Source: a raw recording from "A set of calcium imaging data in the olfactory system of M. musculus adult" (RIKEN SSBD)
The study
In vivo two-photon GCaMP imaging at several levels of the adult mouse olfactory system, comparing activity during nasal airflow and during odors at several dilutions.

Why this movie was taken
It is one trial of a concentration series in one mouse, alongside acetophenone and guaiacol at other dilutions and a no-odor blank. The mouse is tracheotomized, with artificial sniffing at one cycle per 0.6 s (inferred). GCaMP3 (brighter when calcium rises) is in mitral/tufted cells, probably their dendrites in glomeruli (inferred). Odor: acetophenone 1:2700 (inferred from the file label). Stimulus times are not recorded; onset at about 55 s is inferred from other trials in the series. Both panels show the same 477 x 24 µm strip (0.66 µm per pixel, enlarged 3x). Top: fluorescence in gray, fixed contrast. Bottom: dF/F against the mean of 48-53 s, blurred by 4 µm: black no change, red +30%, yellow +80%, white +150% or more, blue -25%, cyan -50%. 211 frames, 0.104 s apart, each the mean of 3 scans, cover 48.0-69.9 s of a 73 s recording. No motion or bleaching correction; detector offset not subtracted. Nothing outside the narrow strip is seen.

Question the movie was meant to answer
Does fluorescence in this strip change during the trial and, if so, where, when and in which direction?

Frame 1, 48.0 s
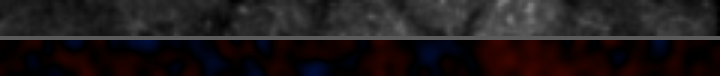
Mitral and tufted cells, the output neurons of the olfactory bulb, are probably seen here through their apical dendritic tufts, which branch inside glomeruli. Each glomerulus collects axons from sensory neurons expressing one odorant receptor. Those axons release glutamate onto the tufts, while periglomerular and other local interneurons restrain both the axons and the tufts. Calcium entering the tufts during depolarization and spiking brightens GCaMP3, which lags the electrical activity and smooths it. In other work, airflow alone also drives some glomeruli, because many sensory neurons respond to mechanical pressure, so the artificial sniffs may impose a rhythm before any odor arrives. The trial asks which tufts dilute acetophenone excites or suppresses on top of that.

The tufts are in their pre-odor state, about 7 s before the inferred onset. GCaMP3 labels mottled, fine-textured patches separated by darker gaps, consistent with neighboring glomeruli, although a 24 µm strip cannot show whole outlines. Most patches sit slightly above or below their own baseline mean. The brightest patch and the tissue beside it are modestly raised together over some 80 µm, which could be a sniff-driven or spontaneous calcium rise, but tissue movement could do the same. One frame cannot separate these. Resting brightness reflects expression and focus as well as calcium, so it does not rank activity.

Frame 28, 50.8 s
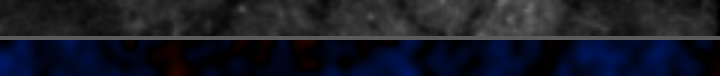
The tufts are already following the artificial sniffs, before any odor. GCaMP3 rises and falls across most of the strip about once every 0.6 s, peaking near 48.7, 49.4, 49.9 and 50.5 s, with 50.8 s falling in a trough. No glomerulus is excited or suppressed lastingly. The modest rise over the brightest patch at 48.0 s had gone by 48.4 s because it belonged to one of these cycles.

Airflow is the likeliest drive. In other work, moving air without odor activates sensory axons, partly through mechanosensation, and tufted cells lock to the sniff more often than mitral cells (PMC7378796). The swing is about 9 percentage points in the tissue at both ends of the strip but smaller in the middle, so glomeruli differ in airflow drive or local inhibition. Sideways movement at this rhythm is below 0.1 µm, too little to cause it; a depth change of the same period cannot be excluded yet. At 49.5 s the brightest patch was low while its dimmer neighbor was slightly raised, which could be noise. An odor response must exceed this rhythm.

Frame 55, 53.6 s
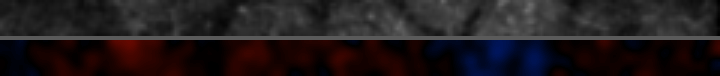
The tufts keep cycling with the sniffs, and slower changes particular to single glomeruli now ride on that rhythm. Most of the strip peaks near 51.1, 51.8, 52.3, 52.9 and 53.5 s, about 0.6 s apart, so the current widespread rise is one more airflow-timed cycle. None of it lasts.

The independent changes are small but outlive one cycle. The dimmer zone two patches before the brightest one rises to about 10% at 51.2 s, then stays roughly 5-8% low from 52.5 to 53.1 s. The brightest patch reaches about 10% at 52.3-52.4 s, was still slightly raised at 52.7 s and is now about 5% low while most other patches are up. Local inhibition, or spontaneous firing of the few mitral and tufted cells that share a glomerulus, could produce such private drifts, which a movement of the whole tissue would not. The labeled puncta stay in place. These events are still far too weak and short to be called odor-like responses.

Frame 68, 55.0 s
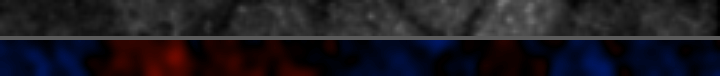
The tufts reach the inferred odor onset still following the sniffs, with no lasting excitation or suppression. This does not mean acetophenone is ineffective: odor must still reach the epithelium, bind receptors and drive the sensory axons before tuft calcium can rise, and the onset time is itself uncertain.

Much of the strip is raised at 53.5-53.6 s, low at 53.8 s, raised at 54.1 s, low at 54.5 s, raised at 54.8 s and low again now, three more cycles of about 0.6 s. GCaMP3 is fast enough to follow them: at body temperature it loses calcium with a half-time near 0.13 s (calculated from the off rate of 5.3 per second in PMC4630588), so a brief burst of calcium in each sniff can rise and fall within one cycle. The tissue beyond the brightest patch swings from about +5% to -4% between 54.8 and 55.0 s on this schedule. The tufts around one dimmer patch do not join the last trough but are about 7% up, which is within their earlier range.

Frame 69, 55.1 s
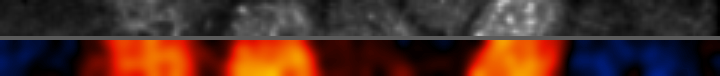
Three glomeruli have abruptly become active, the first change well beyond the sniff rhythm. Within one 0.1 s step, GCaMP3 in their mitral and tufted dendrites rises by roughly 40-50% on average, and by up to about 60% locally, in the brightest patch and two dimmer ones. Each active zone is about 50-55 µm wide, a plausible glomerular width, and has a fairly sharp border. The tissue between them barely rises, and the far ends of the strip stay slightly low, within their usual range. A focus shift would not readily pick out three separate patches, so calcium entry is much likelier.

Acetophenone probably reached sensory neurons with several receptor types in one inhalation, and their synchronized glutamate release depolarized the tufts nearly together. The two dimmer patches were already slightly raised at 55.0 s, but too weakly to show that they led. Earlier sniffs produced nothing comparable, and the no-odor blank of this series has no such jump, which argues against routine airflow or a pressure pulse at odor switching. The uncertain onset gives no latency, and persistence is untested.

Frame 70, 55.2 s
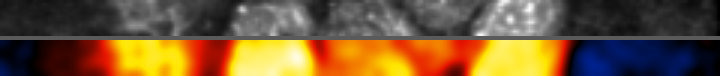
The response is both strengthening and recruiting more glomeruli. In the three that led, GCaMP3 in the mitral and tufted dendrites climbs from about 50-70% to roughly 80-120% above baseline. The rise continues over a second step, so this is no single-frame flicker. Calcium is probably still entering, though the sensor's slow rise would also stretch a brief burst.

The tufts between the second leader and the brightest patch, near baseline 0.1 s ago, now rise by about 40-80%. Their fine texture brightens in place and a less active gap still sets them off from the brightest patch, so stray light from their neighbors is unlikely to explain it all. They probably belong to one or two other glomeruli whose receptors bind acetophenone more weakly, making their sensory axons fire later. Slower tuft recruitment through local circuits is an alternative.

The dim tissue beyond the brightest patch stays slightly low, which could be lateral inhibition but does not clearly exceed the earlier flicker.

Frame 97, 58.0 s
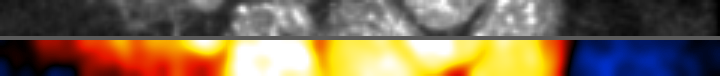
The active glomeruli now re-excite with each sniff, and they follow different time courses. In the brightest patch GCaMP3 swings between peaks of about 120-130% and troughs of 75-85% roughly every 0.6 s; 58.0 s follows a trough. The late zone beside the second leader swings in step. Each inhalation probably brings fresh odor and a new volley of glutamate. The first leader loses height with successive sniffs, from about 130% to 45%, while the second stays near the top of the measurable range, 150%. Sensory adaptation or feedback inhibition of its axon terminals could make the first transient; odor offset would not explain neighbors staying high.

The two late zones climbed past the brightest patch in relative terms, so starting late did not mean responding weakly. A small rounded patch between the first two leaders built up over about 1-2 s, suggesting slow recruitment.

Beyond the brightest patch, tissue has stayed roughly 10% low for nearly 3 s and its sniff rhythm has almost vanished. A focus shift would not stop the rhythm. Lateral inhibition could, but so could reduced glutamate release from its own axons, which accompanied most mitral/tufted suppression in other work (PMC8059884).

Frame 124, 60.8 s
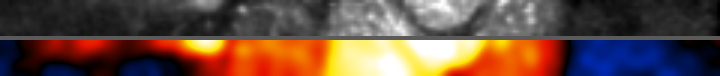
The glomeruli that led the response are adapting while odor is probably still arriving, whereas the late-recruited ones hold. The second leader's mitral/tufted dendrites decline steadily from about 150% above baseline at 58.2 s to 100% by 60.0 s and 45% now. The brightest patch keeps jumping with each sniff, but its peaks shrink from about 115% to 70% and its troughs from 65% to 45%. Because it and the late zones are re-excited as late as 60.5-60.7 s, odor offset cannot explain these declines. Sensory-neuron adaptation or feedback inhibition of the axon terminals fits better; in other work, habituation of glomerular responses after prolonged odor reflected reduced peripheral input (PMC4585128). The first leader has faded almost to baseline, and parts lie slightly below it.

The two late zones still peak near 140% on every sniff, and the small rounded patch stays near 90-125%. Their axons may carry receptors that adapt less at this dose, or local excitation may sustain them.

The dim tissue beyond the brightest patch stays about 12% low with hardly any rhythm, so its suppression persists as the leaders weaken. A fixed focus shift would not silence the rhythm.

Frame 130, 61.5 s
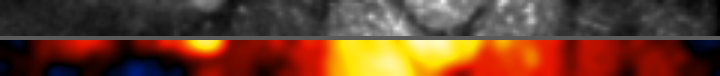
Tissue that was held low during the odor response now swings into excitation. In the dim zone beyond the brightest patch, GCaMP3 leaves its level of about 13% below baseline at 61.0 s, crosses to 11% above it at 61.1 s, peaks near 22% at 61.2-61.4 s and is about 16% now. A fine oblique process brightens in place, and two textured areas rise on either side of a darker gap, probably the tufts of two glomeruli.

Suppression ended here within one sniff, probably because the stimulus ended. Release from lateral inhibition with rebound firing is one reading. However, in the no-odor blank this same tissue sinks more slowly by roughly 10% and also jumps up near 61.7 s without strong excitation beside it. A change of airflow at the end of the stimulus, or relief of its own sensory axons, could therefore contribute. The brightest patch and late zones also rise at 61.1-61.3 s, so a sniff times the jump.

The second leader instead keeps falling, to about 15%, which argues against a uniform focus change. The two late zones and small rounded patch stay strongly active, at about 75-100%.

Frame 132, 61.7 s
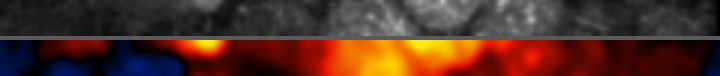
The excitation is ebbing across most of the strip, and the tufts in the two late zones are now joining the decline. GCaMP3 there falls from roughly 95% above baseline to about 60% in 0.2 s, while the small rounded patch falls more slowly. Waning sensory drive and calcium clearance probably contribute, with GCaMP3 itself slowing the apparent decay.

The dim tissue beyond the brightest patch loses about half its rise within 0.1 s, from roughly 16% to 9%, and then holds near 8%. The brightest patch, second leader and tissue around the first leader also slip. Such a shared drop is what the end of a sniff-driven burst should look like: it comes 0.3-0.4 s after the last rise, as the troughs did before the odor. It is also within reach of GCaMP3, whose calcium unbinds with a half-time near 0.13 s at body temperature (calculated from PMC4630588), so no focus shift is needed. The dim tissue stays above baseline even in this trough, so its suppression has ended and some extra excitation remains.

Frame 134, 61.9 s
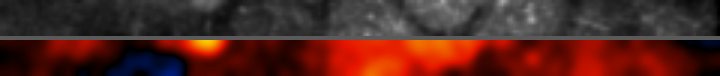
The two late-recruited zones are shutting down while the tufts beyond the brightest patch become active again. GCaMP3 in the late zones falls from about 60% to 35-40% above baseline, well under half its 61.5 s level. They had been re-excited at every sniff until 61.25 s, but this sniff brings no upswing, so odor has probably stopped reaching their axons. Their decline, with a half-time near 0.35-0.45 s, is slower than GCaMP3's own unbinding, so gradual calcium clearance or fading firing sets the pace. The small rounded patch fades more slowly still, suggesting some drive persists.

The dim tissue meanwhile climbs from 8% to about 16% over two successive steps, strongest in the same two textured areas as before, and the far end of the strip rises too. This second rise follows the first by about 0.6 s, the sniff period seen before the odor. Airflow is therefore probably driving these tufts again, now that their suppression has ended. Neighbors moving in opposite directions argue against a single focus shift.

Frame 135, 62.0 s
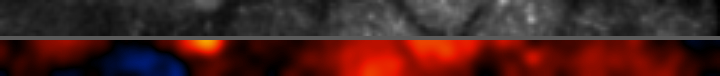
The two late zones keep shutting down without any new sniff response. In 0.1 s, GCaMP3 falls from about 34% to 26% above baseline in the first and from 41% to 33% in the second. The margin beside the second leader fades ahead of the core, which still holds near 35%. Calcium entry has probably nearly stopped at the margin, whose dendrites may be more weakly driven or belong to a neighboring glomerulus. The labeled texture moves by less than 0.1 µm in this step, so sideways movement does not explain the retreat.

The small rounded patch loses about a fifth of its remaining rise but is still the most active relative to baseline, consistent with some continuing drive.

The lower part of the tufts around the first leader remains roughly 5-10% below baseline. That fits lingering inhibition or reduced spontaneous firing after strong excitation, but it is small enough that focus drift could contribute. Beyond the brightest patch, the second rise eases slightly as its sniff cycle turns over.

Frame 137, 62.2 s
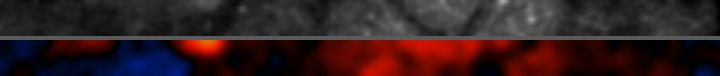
The second rise beyond the brightest patch has ended about as quickly as the first. GCaMP3 in these mitral/tufted dendrites falls from about 13% above baseline to 6% in one step, then to 3% by 62.2 s. Calcium entry has probably paused between sniffs, because the trough comes 0.3 s after the peak, as in the pre-odor cycles, and GCaMP3 can unbind calcium this fast at body temperature. The far end of the strip dips with it, as expected of shared airflow drive. The second leader and brightest patch change little, which argues against a depth change of the whole strip.

The late zones keep clearing calcium without any cycle of their own, from about 26-33% to 15-22%. The small rounded patch falls from about 43% to 35%, so its remaining drive is probably fading too. The second leader's tufts are back near baseline. Around the first leader, the reduction of up to roughly 10% spreads. That fits lingering inhibition, and part of it is probably the same sniff trough.

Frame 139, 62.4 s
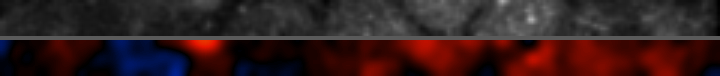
The tufts beyond the brightest patch are becoming active for a third time. GCaMP3 there climbs from about 3% to 11% above baseline, in the same two textured areas as before. This rise starts roughly 0.6 s after the second, as the second did after the first, and 0.6 s is also the rhythm these tufts kept before the odor. Airflow in each artificial sniff is therefore the likeliest drive; residual odor is not required. What differs from the pre-odor state is the raised level on which the cycles ride, which could be rebound after suppression.

The late zones keep clearing calcium, to about 8-16% above baseline, and the small rounded patch fades from about 35% to 25%. Although they share the imaging plane, these zones show no sniff-timed rise, so a depth change of the whole strip does not explain the rhythm. The brightest patch roughly holds, while the second leader's tufts dip slightly below baseline at one margin. The reduction around the first leader shrinks toward the small rounded patch, so part of its recent spread was only brief.

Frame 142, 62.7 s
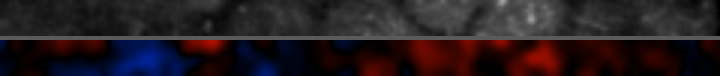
The third rise beyond the brightest patch has run its course, so these mitral/tufted dendrites have again been active only briefly. GCaMP3 there peaks at about 13% above baseline at 62.5 s, then falls to 3%. The three peaks, at 61.25, 61.9 and 62.5 s, get smaller. Yet after the initial jump each cycle swings by about 10 percentage points, much as before the odor. It is the level beneath the cycles that sinks, from roughly 11% to 7%. The airflow drive is thus probably constant, while a slower excitation left by the end of suppression fades, as a rebound would.

The brightest patch stays near 9% with little rhythm, and neither late zone shows any. They share the same plane, so a uniform depth change is unlikely to make the cycles. The late zones ease to about 3-11% and the small rounded patch to about 15%, their calcium largely cleared. Tufts of the first leader now lie about 8% below baseline, compatible with suppression after strong excitation; the second leader's dip of 2-3% is still within its pre-odor range.

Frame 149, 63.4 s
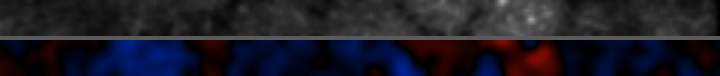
The tufts beyond the brightest patch go through a fourth brief rise before falling quiet. GCaMP3 there climbs from baseline at 62.8 s to about 10% at 63.0 s and is slightly below baseline now. This comes about 0.5 s after the third peak, consistent with the artificial sniffs at this frame rate. The swing is still about 10 percentage points; only the level beneath it has sunk, to roughly 2-5%. Rebound is therefore fading while airflow drive continues. The far end near the first leader cycles too, from about -3% to 11%, peaking roughly 0.1 s later, so airflow may drive some tufts at a different phase.

The late-recruited glomeruli have nearly finished clearing calcium: the first late zone slips about 6% below baseline, while the second and the small rounded patch fall to about 4%. None of them cycles clearly with the sniffs, although all share the imaging plane. The first leader's tufts stay about 5-10% low throughout, fitting lasting suppression, or drift. The brightest patch stays elevated only in spots, bordered by lowered ones near its puncta, where a slight displacement could contribute.

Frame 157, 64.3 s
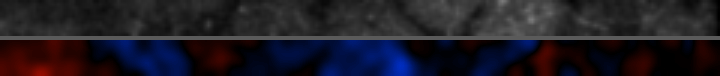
The far-end tufts beside the first leader now carry the clearest rhythmic excitation. GCaMP3 there climbs from baseline to about 11% above it at 63.7 s, falls back by 64.1 s and is rising again to about 8% now. With the earlier peak near 63.1 s, the spacing is about 0.6 s, which fits airflow drive from each artificial sniff. Beyond the brightest patch, the tufts still cycle, with peaks near 63.6 and 64.3 s, but around their pre-odor level, so their rebound has gone and only the usual rhythm remains. The far end swings by a similar amount but rides a few percent above baseline. The two ends therefore differ mainly in tonic level, perhaps because inhibition at the far end has eased.

The late-recruited zones have lost their excitation: the second reaches baseline, while the first deepens to about 10% below, with a swing of only a few percentage points. Suppression or reduced airflow drive after prolonged firing is plausible there, but the strongest dip hugs the dark gap, where slight displacement would matter. The first leader stays low, and the brightest patch fades to scattered spots.

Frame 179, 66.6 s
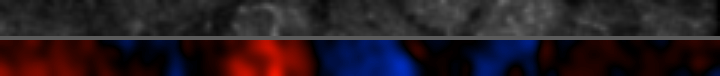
The second leader's glomerulus becomes active again, well after its odor response ended. Its mitral/tufted dendrites are slightly below baseline at 64.7 s, reach about 10% above it by 66.1 s and about 15-20% now, 24% in the strongest processes. They gain this in steps timed to the sniffs. A curved band of labeled processes brightens in place around a dimmer core, while the adjoining first late zone stays about 10% low. That contrast favors local calcium entry over a focus shift. A spontaneous burst, rebound as inhibition lifts, or residual odor could drive it; about 11 s after response onset, direct odor drive is the least convincing. Growing responsiveness to each airflow volley would fit the steps.

The far-end tufts rise and fall every 0.6 s, peaking near 64.9, 65.5 and 66.1 s, and tissue beyond the brightest patch keeps the same rhythm slightly earlier. The first late zone and the brightest patch barely cycle, although they lie in the same plane, so airflow-driven calcium explains the rhythm better than movement does. The first leader's tufts move back toward baseline, so their suppression was probably reversible, and bleaching alone cannot explain it.

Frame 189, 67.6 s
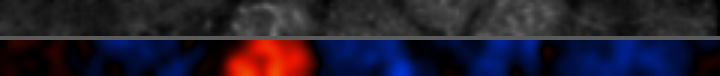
The second leader's glomerulus eases, then becomes active again more strongly, so its late excitation waxes and wanes with the sniffs. GCaMP3 in its mitral/tufted dendrites peaks near 19% above baseline at 66.7 s, slips to 10% by 66.9-67.0 s, returns to 20% at 67.3 s and now climbs to about 27%, nearly 40% in the strongest processes. The same curved processes brighten in place, and the border with the first late zone, still about 10% low, stays sharp.

The far-end tufts peak near 66.7 and 67.3 s, one sniff apart, then drop almost to baseline as the second leader keeps rising. That opposition makes a shared focus shift a poor explanation for the second leader. Its renewed spiking is probably rebound or spontaneous bursting, timed by airflow volleys and building from one to the next. The tissue beyond the brightest patch falls into its own trough with the far end, as it has every 0.6 s.

The first leader's tufts dip, briefly rise above baseline at 67.3 s and dip again, following the same rhythm about a slightly low level, so their recovery is incomplete.

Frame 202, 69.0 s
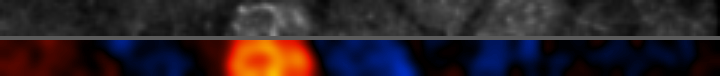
The second leader's glomerulus becomes more active than at any time since its odor response faded. GCaMP3 in its mitral/tufted dendrites crests near 36% above baseline at 67.8 s, eases to 23% by 68.1 s, recovers to about 30% at 68.4 s and climbs to 47% now, nearly 60% in the strongest processes. The curved processes rise more than the core they surround, and the neighboring lobe dims and recovers with them, which suggests shared drive. Inhibitory rebound should fade rather than grow some 14 s after response onset, so it is now less likely. Spontaneous bursting led by external tufted cells fits better, perhaps spread by electrical coupling; slice work found few if any chemical excitatory synapses among external tufted cells (PMC8664379), so a recurrent glutamatergic loop among them is not a safe assumption.

The far-end tufts peak near 67.9 and 68.5 s at about 12-15%, one sniff apart, with a return to baseline between. Tissue beyond the brightest patch cycles in near step. The first late zone stays about 10% low with hardly any rhythm, and the first leader slightly low, compatible with lingering suppression or drift.

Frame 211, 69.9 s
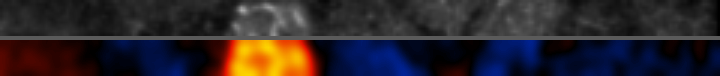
The second leader's glomerulus ends the movie still strongly active. GCaMP3 in its mitral/tufted dendrites climbs to about 60% above baseline by 69.5 s, with most of it between 50 and 75%, then roughly holds, the core lower than the curved processes around it. Without the earlier dips, this looks less like separate bursts than a sustained build-up. Overlapping external tufted cell bursts could sustain calcium entry, but they are not visible here, and the frames stop before the excitation ends. A spontaneous origin is plausible because this glomerulus also drifts up and down by itself in the no-odor blank, though much more weakly.

The far-end tufts peak near 69.2 and 69.7 s, with a return to baseline between, continuing the sniff rhythm they have kept since before the odor. The first leader's tufts and tissue beyond the brightest patch lift faintly in step. The second leader rises through the 69.4-69.5 s trough, which separates it from that rhythm and from any shared movement. The first late zone stays about 10% low and nearly free of rhythm, compatible with lasting inhibition, reduced airflow drive or drift.

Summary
Each glomerulus collects sensory axons carrying one receptor type. Their glutamate depolarizes mitral/tufted dendrites, calcium enters and GCaMP3 brightens, while local interneurons restrain both axons and dendrites. Before the odor, most tufts already cycle every 0.6 s with the artificial sniffs, by up to about 9 percentage points. At 55.1 s three glomeruli became active together, and by 55.2 s others between them had joined. Each sniff re-excited the brightest patch and the first late zone strongly. The first leader faded from about 56 s, the second from about 58.3 s, and the brightest patch's sniff peaks shrank, all while odor was probably still arriving, so adaptation or feedback inhibition is likely. The late zones followed every sniff until 61.25 s, then cleared by about 63 s, the small rounded patch soon after. Tissue beyond the brightest patch stayed about 10-13% low and almost lost its rhythm, then jumped above baseline at 61.1 s. Its sniff cycles resumed at their pre-odor size on a raised level that sank to baseline by about 64 s. The second leader became active again from about 66 s and was about 60% above baseline at 69.9 s.

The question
Fluorescence clearly changes. Strong, patchy increases begin at 55.1 s and spread at 55.2 s, peaking above 100% and in places beyond the 150% display limit. They end at different times between about 58 and 63.4 s; odor offset near 61 s is inferred. The second leader's late rise is clear at 66.6-69.9 s. The tissue beyond the brightest patch decreases from 55.2 to 61.0 s. That is probably reduced activity, because its rhythm is lost too, but the no-odor blank shows a slower, partly similar dip and jump. The low levels in the first leader from about 62 s and the first late zone after 63.4 s could include drift. In the blank these glomeruli change by only a few percent on average after 55 s, and acetophenone 1:100 excites the same set, so the main response can be assigned to acetophenone. This is one trial, and the unsubtracted offset makes percentages approximate.

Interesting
1. The second leader reactivates alone about 11 s after response onset, stepping up with sniffs. Spontaneous external tufted cell bursting could drive it. The 1:100 trial lacks it, and the blank shows only weak drifts there. I am confident of the rise, not its cause. Compare repeats, record external tufted cells, and block glutamate receptors and gap junctions locally.

2. Neighboring glomeruli end their responses differently: both leaders fade during the odor, while the late zones keep following sniffs to about 61 s. At 1:100 the second leader and brightest patch fade earlier, which fits concentration-dependent adaptation. I am confident of the contrast. Image glutamate release from sensory axons together with tuft calcium, and block presynaptic GABA-B receptors.

3. The airflow rhythm depends on glomerulus and state. It vanishes beyond the brightest patch during odor, and afterwards nearly disappears from the first late zone and brightest patch while persisting at both ends of the strip. Movement of the whole plane would not do this, so I am fairly confident it is mostly neural. Lateral inhibition and reduced sensory input are both possible causes; other work favors reduced glutamate input for most suppression (PMC8059884). Record airflow with a calcium-insensitive red label, vary the sniff rate, and pause sniffing.

